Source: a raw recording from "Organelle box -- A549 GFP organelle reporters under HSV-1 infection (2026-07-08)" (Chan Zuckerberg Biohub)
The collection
Live A549 human lung adenocarcinoma cells, each well carrying one GFP-tagged organelle marker, were left uninfected or given mCherry-tagged herpes simplex virus 1 (HSV-1) at MOI 3 and imaged by spinning-disk confocal. With this marker there are 32 infected fields (wells B3, C3) and 18 uninfected control fields (wells A3, D3).

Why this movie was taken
It is one infected field, well B3, of many; nobody chose it for what it shows, so it may be uneventful. Top left: GFP-TOMM70, mitochondrial outer membrane, a maximum projection that may not span the whole cell depth. Top right: label-free phase, one plane. Bottom left: the virus's mCherry, which fills infected cells, one plane. Bottom right: Hoechst (DNA), one plane. Seven frames, at 0, 3, 6, 9, 12, 15 and 18 h after virus was added; 0.351 µm per pixel. Cells can move, divide or detach unseen between frames. Fluorescence is shown at gamma 0.7 with fixed contrast; the brightest parts can saturate. Bleaching, drift and focus are not corrected. Fields of one well may overlap and are not independent replicates.

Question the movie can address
What, if anything, happens to the mitochondria, cell shape, nuclei and viral mCherry signal over 18 h, and how does this compare with uninfected fields?

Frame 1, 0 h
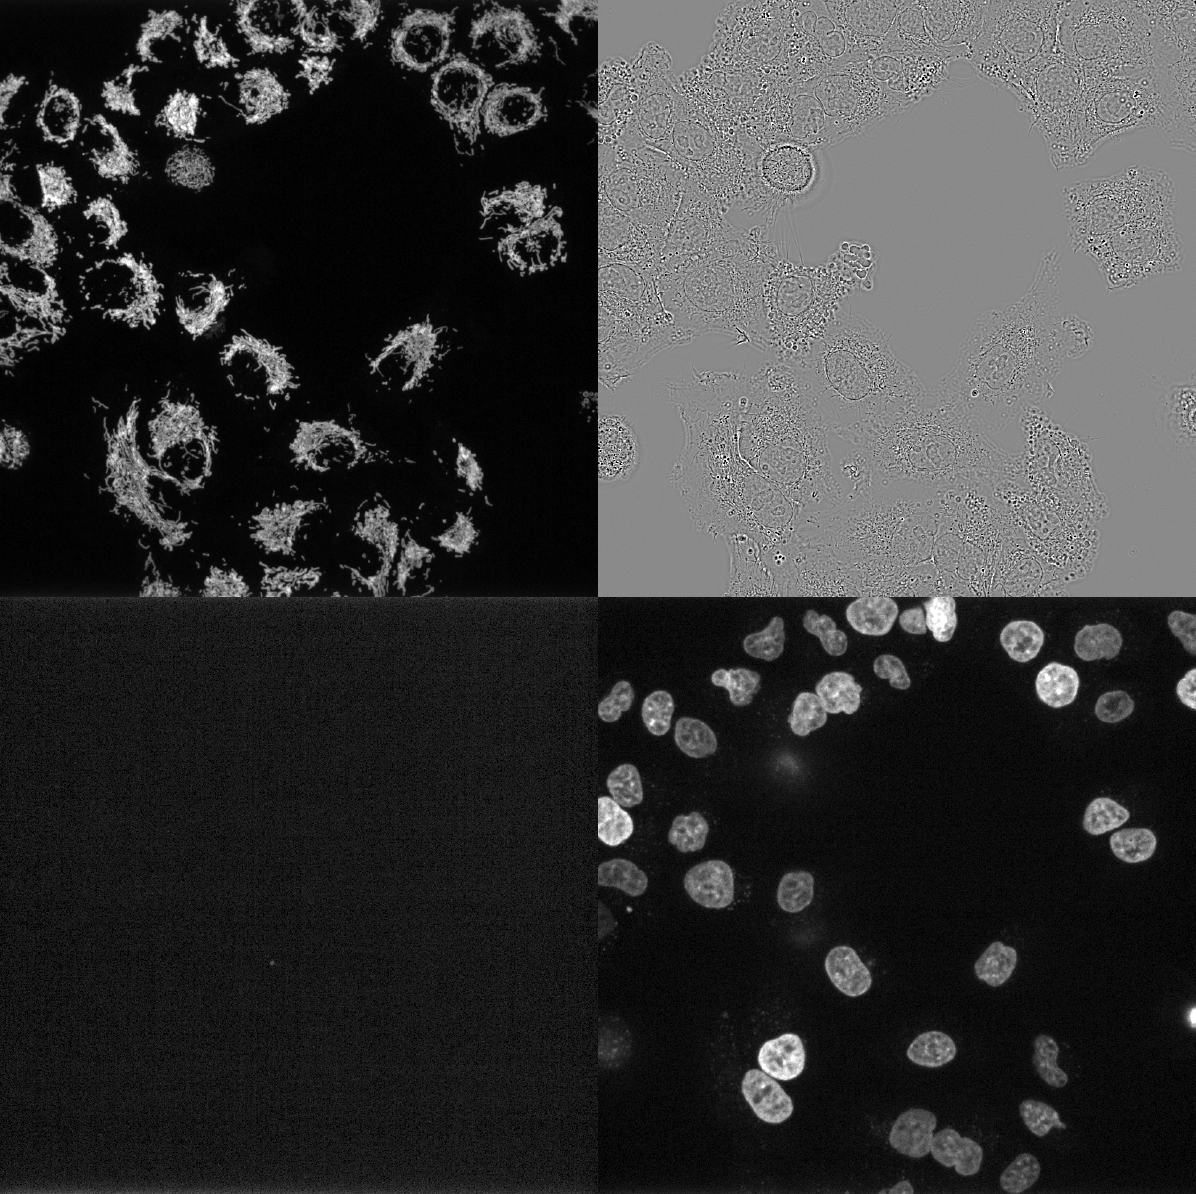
These A549 cells, an epithelial line from a human lung tumour, are at the very start of infection and still run their own programme. They grow as a patchy sheet around a cell-free gap, most of them flat and well spread in phase, with a few rounded cells that could be preparing to divide, loosely attached or dying.

GFP-TOMM70 sits in the mitochondrial outer membrane, where TOMM70 is a receptor for imported proteins and, from other work, a platform for antiviral MAVS signalling. It outlines threads and short rods packed around or to one side of each nucleus, with thinner filaments reaching outward, the form expected when fusion and fission are balanced and microtubules spread the organelles. Hoechst shows smooth oval to lobed interphase nuclei with textured chromatin and dark patches that are probably nucleoli.

HSV-1 delivers its genome into the nucleus, and there takes over transcription, replicates DNA and assembles capsids. Its mCherry must be newly made, so the empty viral channel is expected now and does not tell us which cells virus has entered. At MOI 3, Poisson statistics would leave about 5% of cells without an infectious particle. The experiment asks whether mitochondria, nuclei and adhesion change as viral expression rises; uninfected fields must separate that from ordinary culture drift.

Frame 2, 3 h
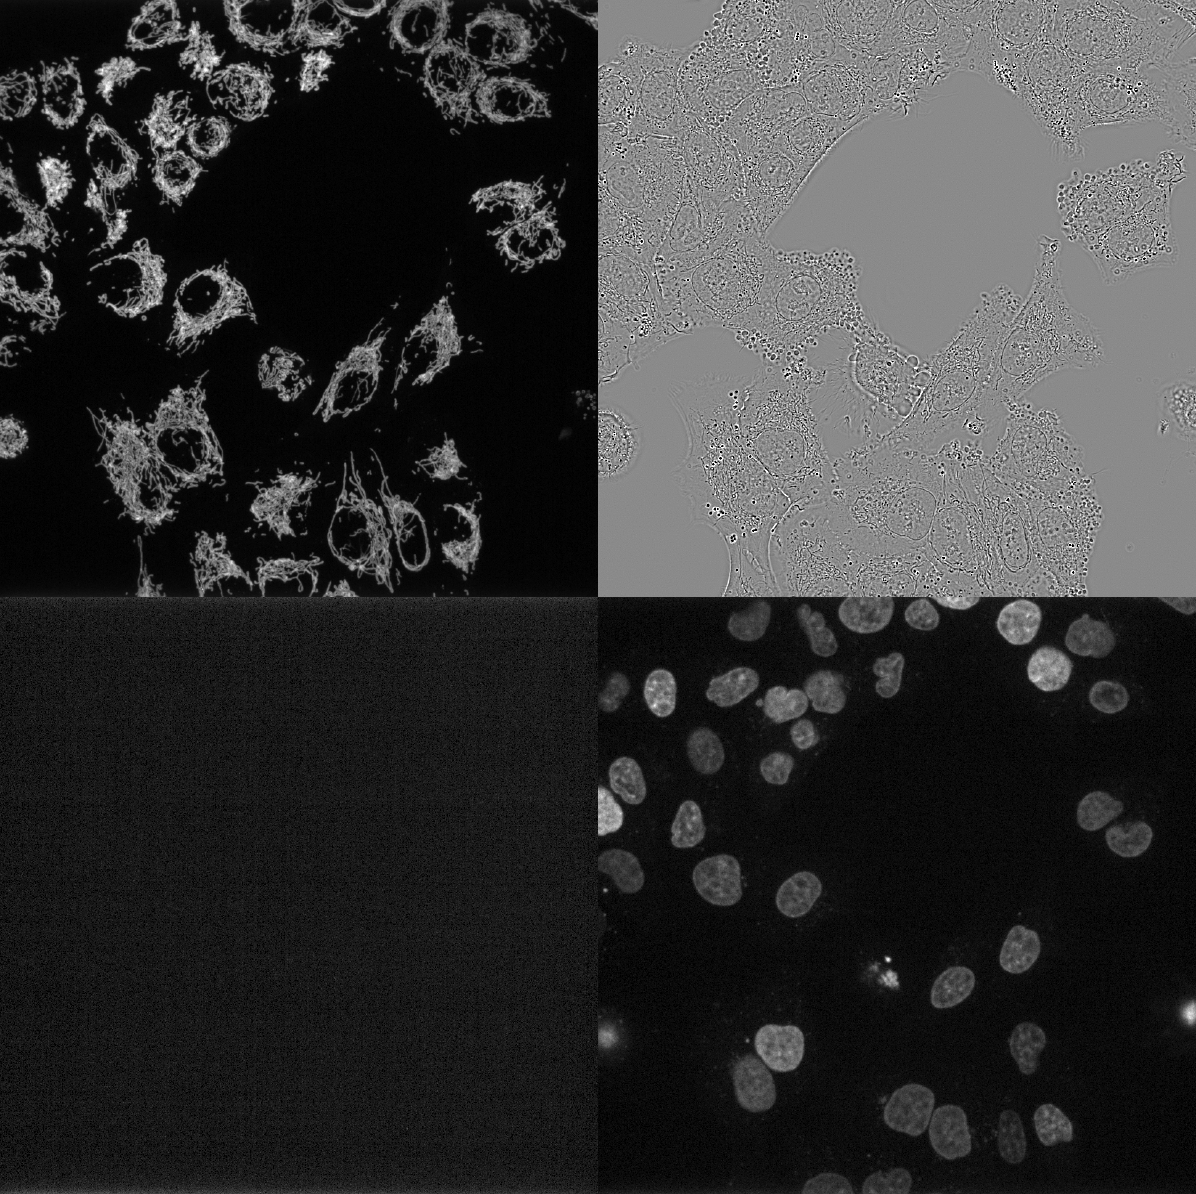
The mitochondria have lengthened: GFP-TOMM70 now outlines longer, smoother, more continuous tubules in most cells, many wrapping the nucleus or running along stretched cytoplasm, where many were short rods at 0 h. Mean connected network length rises by about 45%. A field from a second infected well shows a similar rise, while four uninfected fields change by no more than about 5%, so ordinary culture drift is an unlikely cause. Fusion outpacing fission would produce this; early infection or exposure to the inoculum could trigger it, since viral mCherry is still undetectable. HSV-1-infected cells elsewhere also develop elongated, branched mitochondria (PMC9262197).

The rounded cell beside the gap has probably divided, since two small nuclei, each ringed by mitochondria, now lie near its place. Neighbouring cells have spread, giving the sheet a smooth, taut margin there. Near the centre, one cell has partly rounded and its oval nucleus is replaced by compact bright DNA clumps. This is probably mitosis with some chromosomes out of line, although nuclear fragmentation is possible.

Other nuclei remain intact; their Hoechst dims in uninfected fields too, so dye loss or bleaching explains at least part of the drop.

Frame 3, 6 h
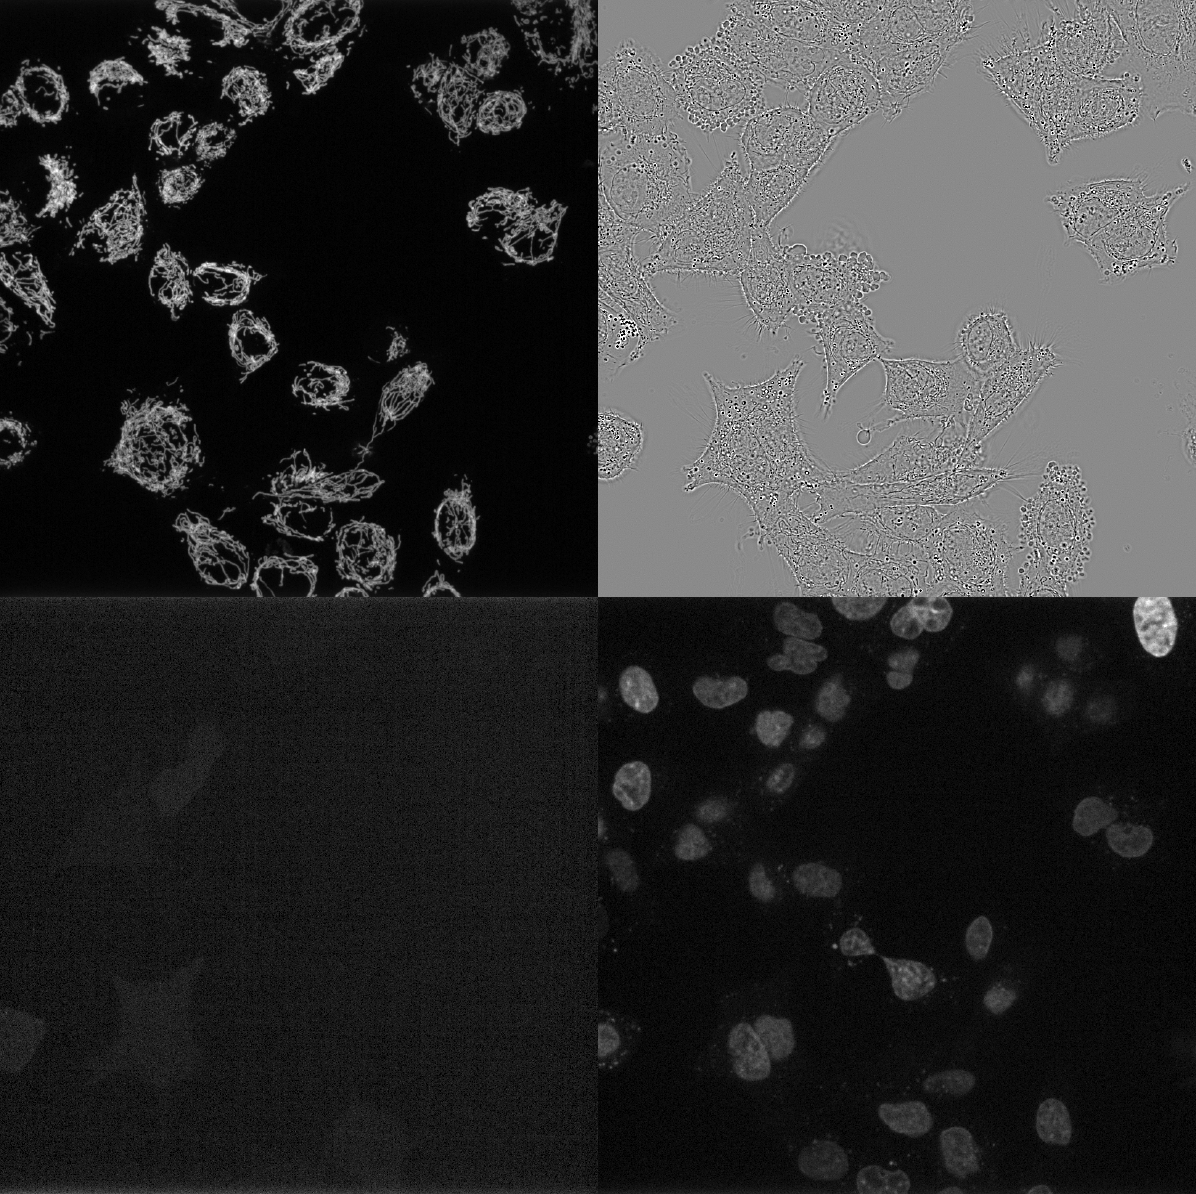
The first viral reporter is now being made: mCherry rises just above background across about a tenth of the cell area, including a star-shaped cell with two nuclei, a rounded cell at the sheet's edge and cells along the gap margin. HSV-1 has therefore reached expression in these cells; others may be infected but still below detection.

The star-shaped cell lies where two cells met along a clear border at 0 and 3 h. That border is no longer distinct, and one mitochondrial cage now surrounds both nuclei. The two cells may have fused, but tight overlap is possible.

The sheet is loosening. Spread cells have pulled into angular shapes with concave edges and fine spikes, probably retraction fibres, and one near the centre has rounded. Cell-covered area falls from about 65% to 57% of the field, as in a second infected well, while four uninfected fields keep spreading. This contraction therefore goes with infection or the inoculum, although it also affects cells without detectable mCherry.

Mitochondria stay tubular, forming sparser, cage-like networks around nuclei, and one long strand runs through a thin cell process. No general fragmentation accompanies early expression. Near the centre, two nuclei joined by a thin Hoechst-positive thread lie where the DNA was clumped at 3 h, so that cell probably divided and left a chromatin bridge.

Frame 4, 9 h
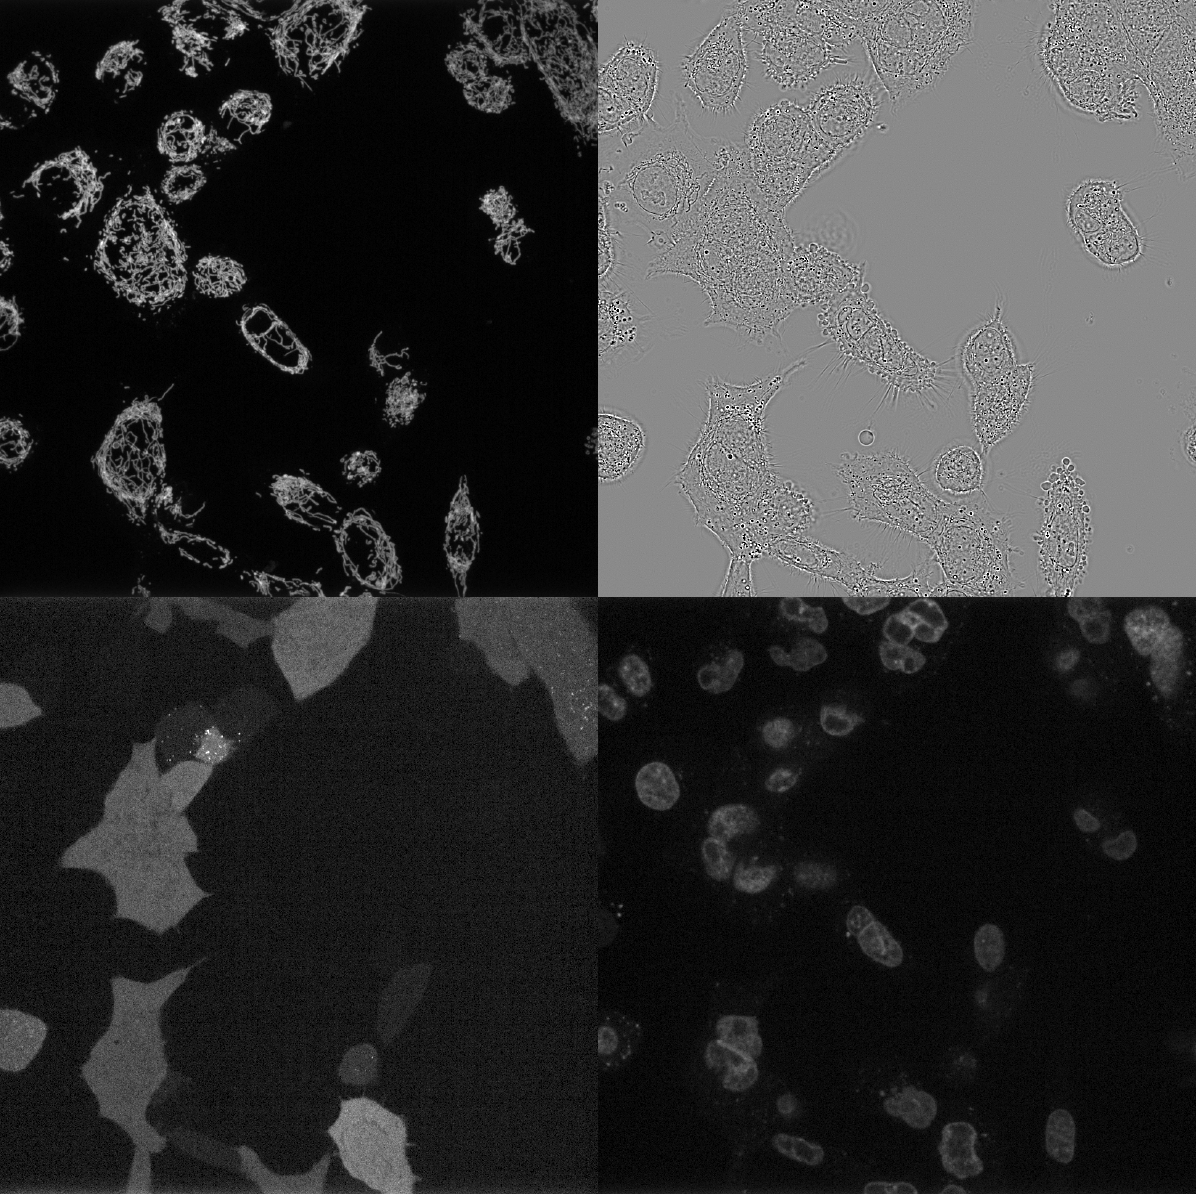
Viral gene expression has taken hold: mCherry is now detectable across a little over half of the cell area, with very different levels between neighbours, probably reflecting different genome doses and start times. Onset differing by more than 3 h between cells is known for HSV-1 (PMC5671993). Many cells are still negative. Bright mCherry puncta already mark a cell in the upper cluster and, more faintly, the large cell across the gap.

In the left part of the sheet, three nuclei have drawn together inside one broad mCherry-positive territory, ringed by what looks like a single mitochondrial network where smaller ones lay at 6 h, and the cell border seen there at 6 h is gone. HSV-1 envelope glycoproteins can fuse neighbouring cells, so this may be an early syncytium, though tight overlap is possible. Several nuclei in expressing areas now have dark interiors and bright Hoechst rims, consistent with viral replication compartments pushing host chromatin outward (PMC6832731).

Mitochondria do not follow mCherry simply: strongly expressing cells keep long tubules, while two shrunken, weakly expressing cells hold short fragments. Rounding also occurs with little or no detectable virus, as in the isolated pair of cells across the gap. The bridged nuclei now seem to lie together in one elongated, mCherry-negative cell, suggesting failed cytokinesis, so multinucleation alone cannot prove viral fusion.

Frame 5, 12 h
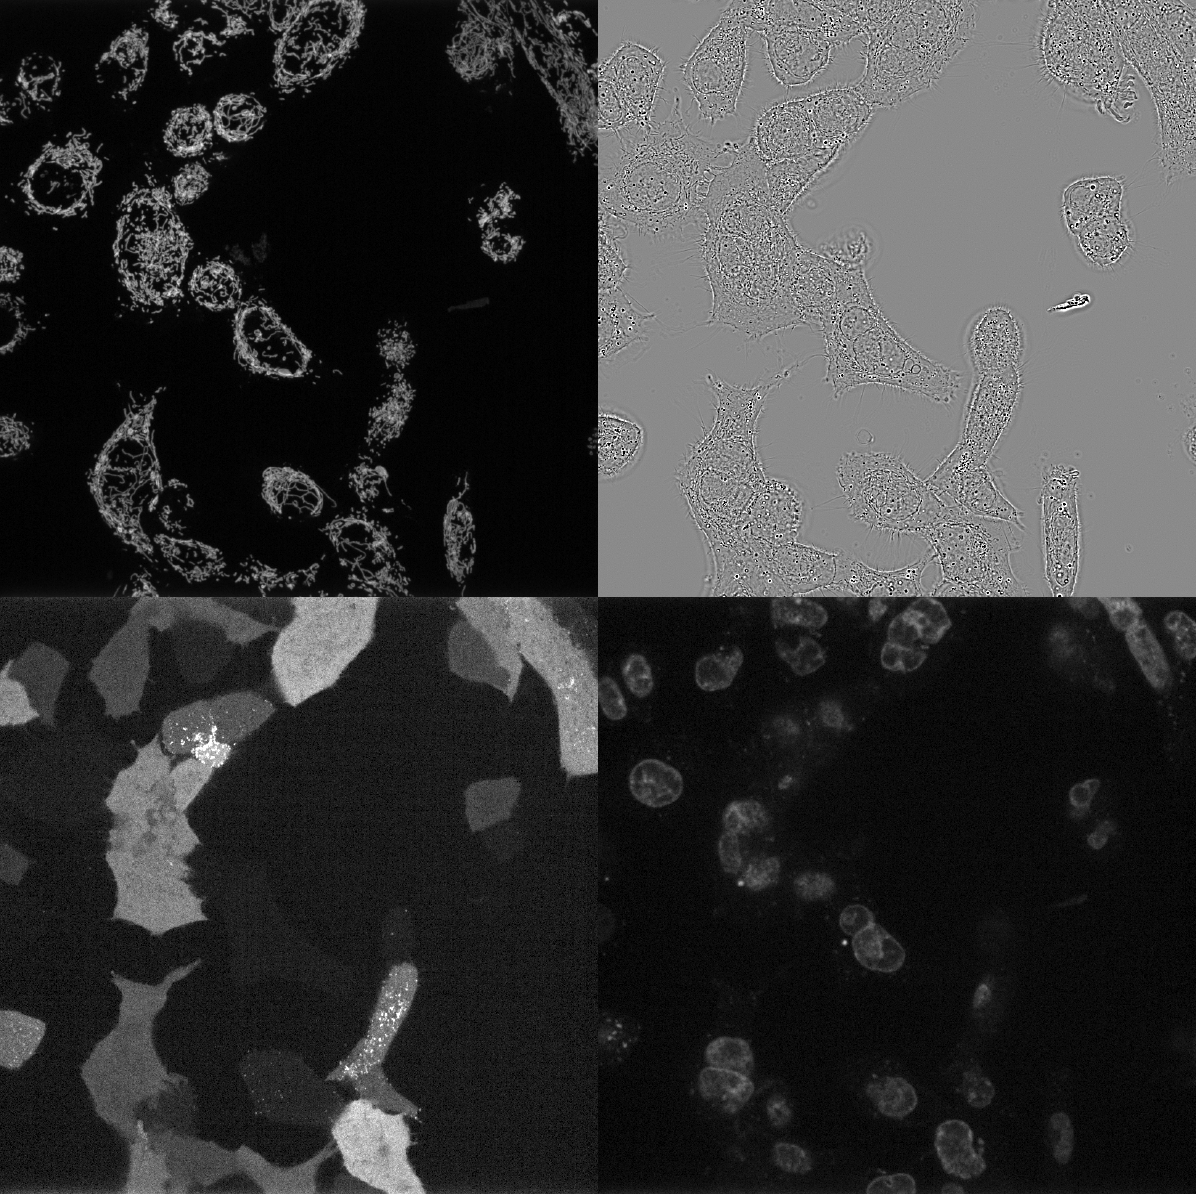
Viral expression is deepening and spreading: mCherry is detectable across about 86% of the cell area, most positive cells contain more than at 9 h, and several negative ones have switched on. Puncta have multiplied in the upper cluster and now also fill an elongated cell in the lower cluster, with some in its neighbours. These probably mark mCherry held in lysosomes or autophagosomes, since mCherry resists degradation there, but protein aggregates or engulfed debris are possible. The two cells of the isolated pair now differ sharply in mCherry.

In the suspected syncytium, the three nuclei stay together and mitochondria have gathered densely among them, near patches that exclude mCherry. Shared microtubule organisation could draw organelles inward this way. Elsewhere many mitochondria look shorter, although the large, strongly expressing cell across the gap keeps long tubules.

The bridged-nuclei cell has respread, its nuclei rounded with bright Hoechst rims and its mitochondrial ring widened and broken into shorter pieces. Its mCherry is just above background, as it is in the broad cell at the left edge, whose nucleus has also gained a rim and cleared areas since 9 h. In both, clearer nuclear remodelling and the first reporter arrive within the same 3 h, so their order is unresolved. The rounded cell in the lower cluster also seems to have respread, so contraction is not yet irreversible.

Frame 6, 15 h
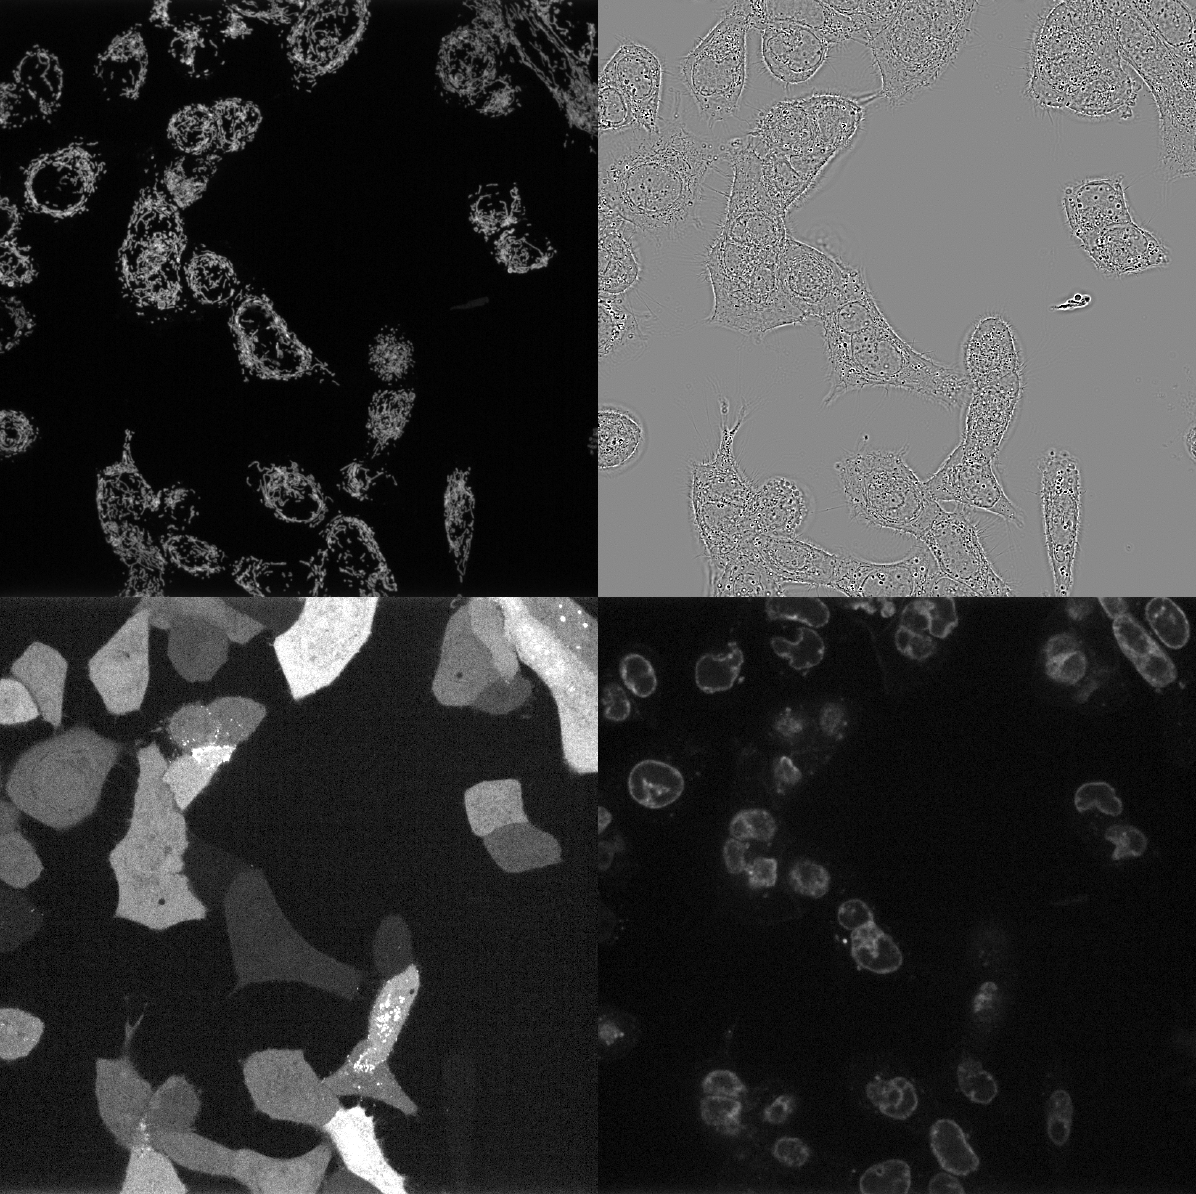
The late-starting cells are now catching up. The broad cell at the sheet's left edge, only faint at 12 h, contains clear mCherry, and the bridged-nuclei cell has also brightened. Their nuclei remodel further as reporter rises: the Hoechst rims sharpen and the interiors empty. Viral expression and chromatin displacement therefore advance together in these cells. More nuclei now show bright rims, dark interiors and deep indentations, consistent with replication compartments displacing host chromatin, although Hoechst alone cannot identify them.

The suspected syncytium keeps its three nuclei and fairly even mCherry, but sharp steps at its borders argue that fusion has not spread to its neighbours. Its mCherry has hardly risen, whereas the cell across the gap has brightened strongly.

Mitochondria mostly remain in perinuclear rings of short pieces, while long filaments persist in the strongly expressing cell at the far side, so reporter level still does not predict fragmentation. One lower-cluster cell has withdrawn a broad process to thin fibres, yet most cells stay attached. The spindle-shaped cell remains nearly mCherry-negative, although its nucleus has begun to clear in one part.

